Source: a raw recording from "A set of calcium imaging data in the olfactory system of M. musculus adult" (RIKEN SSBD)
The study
The authors use in vivo two-photon GCaMP imaging in adult mice to compare activity during nasal airflow and during odors at several dilutions, in sensory neuron cell bodies, their axon terminals in olfactory bulb glomeruli, and mitral/tufted cells.

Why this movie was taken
It is one trial of many, here with increased nasal airflow (rates unknown); an amyl acetate 1:2000 trial is listed alongside it. The target is olfactory bulb glomeruli, inferred to show mitral/tufted cell dendrites. GCaMP (variant not recorded) brightens when calcium rises. Artificial sniffing is inferred at one cycle per 0.6 s. Stimulus times are not recorded; onset at about 43 s is inferred from other trials, offset is unknown. Both panels show the same 449 x 24 µm strip, 0.66 µm per pixel. Top: fluorescence in gray, lightly smoothed. Bottom: dF/F against the mean of 36-41 s, 4 µm blur: black no change, red +30%, yellow +80%, white +150% or more, blue -25%, cyan -50%. 273 frames, 0.102 s apart, each the mean of 3 scans, cover 36.0-63.8 s of a 70 s recording. There is no motion or bleaching correction and no detector offset subtraction, so movement or drift can mimic signal.

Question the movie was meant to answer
Does calcium signal in the glomerular strip change when nasal airflow is increased, and if so when, where and in which direction?

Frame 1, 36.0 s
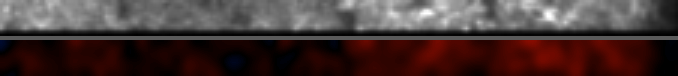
The strip runs across several olfactory bulb glomeruli, neuropil balls where olfactory sensory axons expressing the same receptor excite the apical dendrites of mitral and tufted cells. GCaMP is probably in those dendrites, so its brightness would report calcium entering through synaptic receptors and voltage-gated channels during synaptic drive and spiking. Darker gaps divide the mottled neuropil into domains roughly 75-150 µm wide. Mouse glomeruli have a median effective diameter of about 78 µm (PMC12686850), so the widest, dim stretch may hold more than one. Resting brightness also depends on expression and focus.

In other work, many olfactory sensory neurons respond to air pressure as well as odor, partly through the same cAMP cascade (PMC12506969), and periglomerular and granule cell inhibition reshapes what mitral/tufted cells pass on. Stronger airflow could therefore raise calcium in some glomeruli and lower it in others. This trial tests that.

The bulb is now in its pre-stimulus state, about 7 s before the inferred onset, but it is not silent. The two brighter domains at one end sit about 8-10% above their own baseline mean, while the others are only 2-4% above theirs. The step falls at a gap, which suggests glomerulus-specific activity, probably one phase of the 0.6 s artificial sniff or a slower spontaneous fluctuation. A single frame cannot separate these, or exclude a small focus shift.

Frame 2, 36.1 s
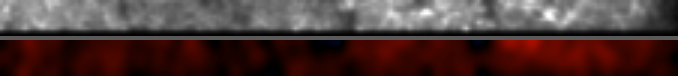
The glomeruli remain in their pre-stimulus state, but they are not all in step. The two bright domains have levelled off, the outermost at about 11% and its neighbour at about 7% above baseline, while the opposite-end domain and the dim neuropil beside it are still climbing, each by about 3% in this 0.1 s, to roughly 6%. The sharp step noted at 36.0 s is therefore softer, because the dimmer domains are catching up, as they would if a shared drive reached their mitral/tufted dendrites slightly later.

The gaps bordering the inner bright domain rise less than the neuropil on either side. That is what mild calcium elevation confined to dendritic tufts would look like, but a small tissue shift across these edges could do the same.

The persistence in the outermost domain fits GCaMP, which typically takes a few hundred milliseconds to decay and so would carry calcium from earlier firing across several frames. Whether this follows the artificial sniff needs at least one full 0.6 s cycle, about six frames.

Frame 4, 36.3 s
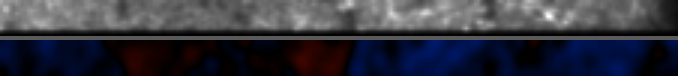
Calcium is probably falling in the mitral/tufted dendrites of three domains, still well before the inferred stimulus. The two bright domains drop steadily through both 0.1 s steps, the outermost from about 11% above baseline to 4-5% below and its neighbour from about 7% above to 6% below. The opposite-end domain falls at nearly the same pace, from about 6% above to 3% below. The dim neuropil between them responds later and less: it holds at or slightly above its mean, and the split falls sharply at gaps, so a glomerulus-specific reading gains support.

This could be the falling phase of an artificial sniff: receptor drive wanes, calcium is extruded and GCaMP dims, with the dim neuropil driven less or at another phase. Ongoing inhibition could add to the fall. The drop is quick for the slow decay I invoked earlier, though a fast GCaMP could manage it. The bright tufts do not visibly move sideways, but a focus shift remains possible. A rebound near 36.6 s would favour sniff coupling.

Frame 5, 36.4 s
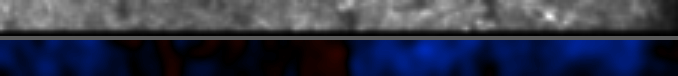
Calcium is probably still falling in the mitral/tufted dendrites, and the fall now reaches nearly the whole strip. The two bright domains drop from roughly 5% to 8-10% below baseline and the opposite-end domain from 3% to 6% below, while the dimmer neuropil between them loses most of its small elevation. Only the tuft neuropil beside the central gap stays slightly raised, by about 3%, so the step there remains sharp.

The decline looks shared, with different timing or depth in each domain. That fits a common sniff rhythm in which receptor drive wanes everywhere but reaches or releases each glomerulus differently, with calcium extrusion, and possibly periglomerular inhibition, setting the fall. A shared decline is also what a focus shift would give, although the step at the gap argues against a uniform one. A rebound near 36.6 s remains the useful test.

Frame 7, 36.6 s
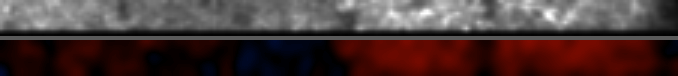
Mitral/tufted dendrites in the two bright glomeruli are probably being driven again by the next artificial sniff, so calcium enters faster than it is cleared. They swing from 8-10% below baseline to 2-4% above it within 0.1 s, then to about 11% above. This takes about 0.2 s, against roughly 0.3 s for the preceding fall, a fast-rise, slower-decay shape typical of GCaMP.

The rebound predicted for 36.6 s has arrived, and it is staggered: the domain at the opposite end is still about 3% low at 36.5 s and only then rises slightly above its mean. The dim neuropil beside the central gap instead slips to its baseline, losing its small elevation. Its drive may lag, or local inhibition may oppose it.

Sniff coupling gains support, although this is only one cycle. The bright tufts stay in place, but rhythmic focus movement remains possible. This is baseline modulation, not a response to increased airflow.

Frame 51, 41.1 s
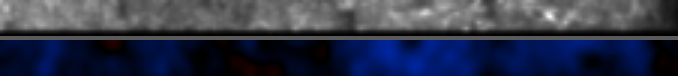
The glomeruli still follow the same rhythm about 4.5 s later, so the system is in a steady pre-stimulus state. Mitral/tufted dendrites are probably driven by each artificial sniff, as air engages sensory neurons through pressure or traces of odor, then clear calcium before the next. In the latest cycle the two bright glomeruli climb from 8-10% below baseline at 40.6 s to 8-10% above at 40.8 s, then fall back by 41.1 s to 7-11% below. Peaks at 36.6 and 40.8 s are 4.2 s apart, which fits seven 0.6 s sniffs.

The order also persists. The inner bright glomerulus nears baseline by 40.9 s while its outer neighbour stays raised, and the opposite-end domain peaks only then, a lag averaging about 0.05 s. Such lags suggest different receptor latency or inhibition and fit poorly with uniform focus movement, though tilting tissue could mimic them. The dim neuropil near the central gap barely modulates, so the local inhibition I suggested at 36.6 s is not needed.

One narrow process about 8 µm wide, crossing the opposite-end domain, brightened between about 38 and 39.5 s and then faded. Either one dendrite gained calcium on its own, or slow movement brought it briefly into focus.

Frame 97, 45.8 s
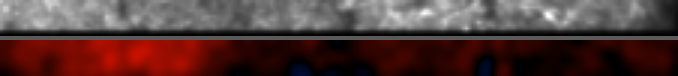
Sensory drive to much of the strip has stepped up and is already relaxing. At about 43.1 s, within a single sniff, calcium in the mitral/tufted dendrites of the opposite-end domain climbs from about 8% below rest to 30% above, and the next sniff, at 43.9 s, peaks near 34%. The dim neuropil just across its gap follows a frame or so later and reaches about 25%. By the latest sniff the opposite-end domain swings between 6% and 21%, so even its trough stays above rest.

The response is graded rather than confined to these two areas. The inner bright glomerulus keeps its roughly 20% swing, but its sniff average shifts up by about 9% and is still about 6% up; its outer neighbour gains about 4%. The dim neuropil nearer the central gap gains only about 5% and soon loses most of it. The wide dim stretch therefore probably contains two glomeruli with different sensitivity.

Stronger airflow has probably increased pressure-evoked drive from receptor-specific sensory axons, so calcium entry outpaces clearance and each sniff rides on a raised level. The early relaxation could reflect adapting sensory neurons or growing inhibition. No sideways movement accompanies the onset, and different steps on either side of gaps fit poorly with a uniform focus shift, though tilt remains possible. The responding neuropil still lags the bright glomeruli, staying high as they fall at 45.8 s, so sniff timing persists.

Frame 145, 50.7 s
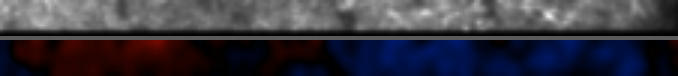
Drive to the mitral/tufted dendrites has relaxed to a lower, steadier level, but not to rest. In the opposite-end domain the sniff-averaged calcium falls from about 13% above rest near 46 s to about 8%, and in the neuropil across its gap from about 14% to 8-9%; both hold nearly steady from about 49 s. Over the latest sniff the opposite-end domain runs from about rest at 50.2 s to 15% above at 50.5 s, while across the gap even the trough stays about 4% raised.

Because the sniff-locked swing survives at about 15% while the level beneath it falls, the sustained drive has probably waned more than the phasic drive. Sensory neurons may be adapting through calcium feedback on the cAMP cascade, or inhibition of their terminals may have grown. A raised level that repeats sniff after sniff makes ended airflow unlikely.

The two bright glomeruli have also relaxed, to 2-3% above their pre-stimulus average, and cycle between 7-9% below and 11-12% above rest. The order holds: the inner bright glomerulus rises first, its outer neighbour follows, and the opposite-end domain peaks last.

The narrow process in the opposite-end domain brightened again from about 46.5 to 48.5 s and faded while the surrounding response continued, so it is not simply following airflow.

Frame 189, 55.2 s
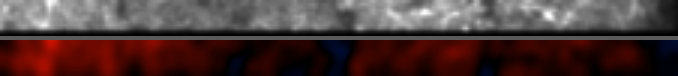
Mitral/tufted dendrites in the opposite-end domain and the neuropil across its gap hold a steady, partly relaxed response. Over the 4.5 s since 50.7 s their sniff-averaged calcium stays about 8-10% and 6-9% above rest. In the latest full sniff the opposite-end domain peaks at about 19% at 54.7 s and falls only to about 4% by 55.0 s before climbing again. The early decline has therefore levelled off, as expected if adaptation or inhibition has come into balance with continuing drive.

The two bright glomeruli now cycle about 9% either side of rest, so the little extra calcium they still carried at 50.7 s has gone, through further adaptation, stronger inhibition or slow baseline drift.

The narrow process in the opposite-end domain brightens again from about 53.5 s and stays brighter than its surroundings even in the trough. It accounts for most of the domain's slight late gain, since the neuropil beside it does not rise. One dendrite may be holding calcium on its own, but a small shift into focus could also explain it. Sniff timing persists: at 55.1 s the inner bright glomerulus again leads its outer neighbour.

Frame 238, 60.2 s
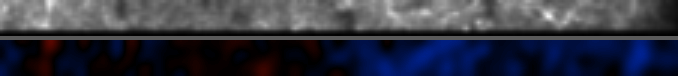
The extra drive has ended, and calcium in several glomeruli drops below its pre-stimulus level before recovering. After the sniff that peaks at 55.2 s, the opposite-end domain falls from a sniff average of about 10% above rest to zero by about 56 s, then to about 4% below near 57.5 s, and is back at rest by 59 s. The neuropil across its gap returns to rest on the same schedule without a clear dip. Airflow has probably returned to its resting rate: fast, simultaneous steps across glomeruli fit poorly with adaptation or bleaching.

The two bright glomeruli also step down at about 55.4 s, to averages 6% (inner) and 8% (outer) below rest, while their sniff-locked swing continues at nearly full size. Both recover only partly, to 2-5% below. The outer one had gained least yet dips most, so the dip is not just the mirror of its excitation. Lingering inhibition, reduced spontaneous sensory drive or airflow that briefly fell below its resting rate could explain it. The neuropil near the central gap changes by less than 2%, which also argues against strip-wide bleaching, but slow drift could add to the incomplete recovery.

The inner bright glomerulus still leads, so sniff timing outlasted the response. The narrow process faded by about 57 s and was bright again by 59.5 s, without any matching change in airflow response. Its slow waxing and waning could be its own calcium activity or local movement.

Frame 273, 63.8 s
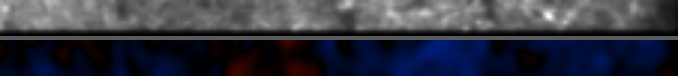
Mitral/tufted dendrites in the opposite-end domain have returned to their pre-stimulus cycle, with calcium falling about 6% below rest at 63.4 s and peaking about 4% above at 63.6-63.7 s. The neuropil across the gap also stays near rest. Holding this range since 60.2 s strengthens recovery after ended airflow over a brief dip.

Both bright glomeruli still rebound within about 0.2 s. The inner one barely exceeds rest, and its sniff average remains 4-5% low, through weaker drive, lingering inhibition or drift. It does not clearly lead the outer glomerulus on this rise, but it falls back first.

A spot about 10 µm across, in the central gap at the strip's edge, brightens in place from about 60.5 s. It reaches roughly 25% above rest at 61.4-62.1 s, with each sniff visible on top, and decays almost to rest by 63.4-63.8 s. The gap is where juxtaglomerular cell bodies lie, so this is probably a spontaneous calcium transient in one such cell or its process. It comes about 5 s after the airflow response ended; local movement is less likely because nothing around it shifts. The narrow process, in contrast, fades from about 62.7 s.

Overall, the trial suggests a graded, reversible calcium increase, largest in the opposite-end domain and the neuropil across its gap, weak in the outer bright glomerulus and central neuropil, superimposed on sniff-locked activity.

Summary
Olfactory sensory axons drive dendrites in bulb glomeruli, probably of mitral/tufted cells, where GCaMP reports the balance of calcium entry and clearance. Before stimulation, the glomeruli follow a 0.6 s artificial sniff. The two bright ones swing about 10% either side of rest, the opposite-end domain follows about 0.05 s later at smaller amplitude, and the central neuropil barely modulates.

At about 43.1 s, within one sniff, calcium jumps. The opposite-end domain peaks near 34% above rest at 43.9 s (up to 47% locally) and the dim neuropil across its gap near 25%. The inner bright glomerulus shifts up by about 9%, the outer and the central neuropil by about 4-5%. All relax over about 4-6 s. The two strongest responders then hold a sniff-averaged plateau 6-10% above rest that still carries the sniff rhythm, while the bright pair drift back to rest.

At about 55.4 s the response ends. The opposite-end domain undershoots to about 4% below rest and recovers by 59 s. The bright glomeruli fall to 6-8% below and recover only partly. At 61-62 s a spot in the central gap shows its own transient, probably a juxtaglomerular cell.

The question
Yes for this trial: calcium rises from about 43.1 to 55.4 s, most in the opposite-end domain and the neuropil across its gap, weakly and briefly in the bright glomeruli and central neuropil. No area falls below rest during the stimulus; decreases appear only after it ends.

The abrupt start and end, about 12 s or 20 sniffs apart, fit a stimulus, and the onset matches the inferred time. In the amyl acetate trial on the same strip, the response starts at the same moment but has a different pattern. The opposite-end domain and inner bright glomerulus rise strongly, the neuropil across the gap changes little after the first second, and the outer bright glomerulus falls below rest. The airflow pattern is therefore not a fixed artefact of the stimulus switching. Sideways drift stays under about 0.7 µm and is absent at onset, so movement poorly explains the steps, although focus was not recorded. Airflow remains the probable cause because its times are unrecorded and this is one trial.

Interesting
1. The tonic calcium gain relaxes early while the sniff-locked swing persists, about 40% larger than before in the opposite-end domain and doubled across its gap. Sensory neurons may adapt, or inhibition may build up. For odors, one study places habituation mainly in sensory neurons (PMC4585128), another finds that bulb output adapts more than its input (PMC8474650). I am confident of the time course, not of the cause. Imaging axon terminals under the same airflow, with and without GABA-B blockade, would help separate these.

2. Calcium dips after the response ends, and most in the outer bright glomerulus, which had gained little. Lingering inhibition, reduced receptor drive or a brief fall of airflow below its resting rate could do this. Confidence is moderate that the dip is real, because it is abrupt and the central neuropil hardly shares it, but low for the cause, and drift may explain the incomplete recovery. Recording airflow, varying its duration and adding a calcium-insensitive marker would test it.

3. Glomeruli differ in sniff timing and airflow sensitivity: the opposite-end domain follows the inner bright glomerulus by about 0.05 s, yet gains most from airflow. The lag could reflect receptor latency or local inhibition. Confidence in the lag is high because it recurs throughout the trial, but any link to airflow sensitivity is a guess. Faster imaging across many glomeruli, sniff-aligned with varied flow, would test both.

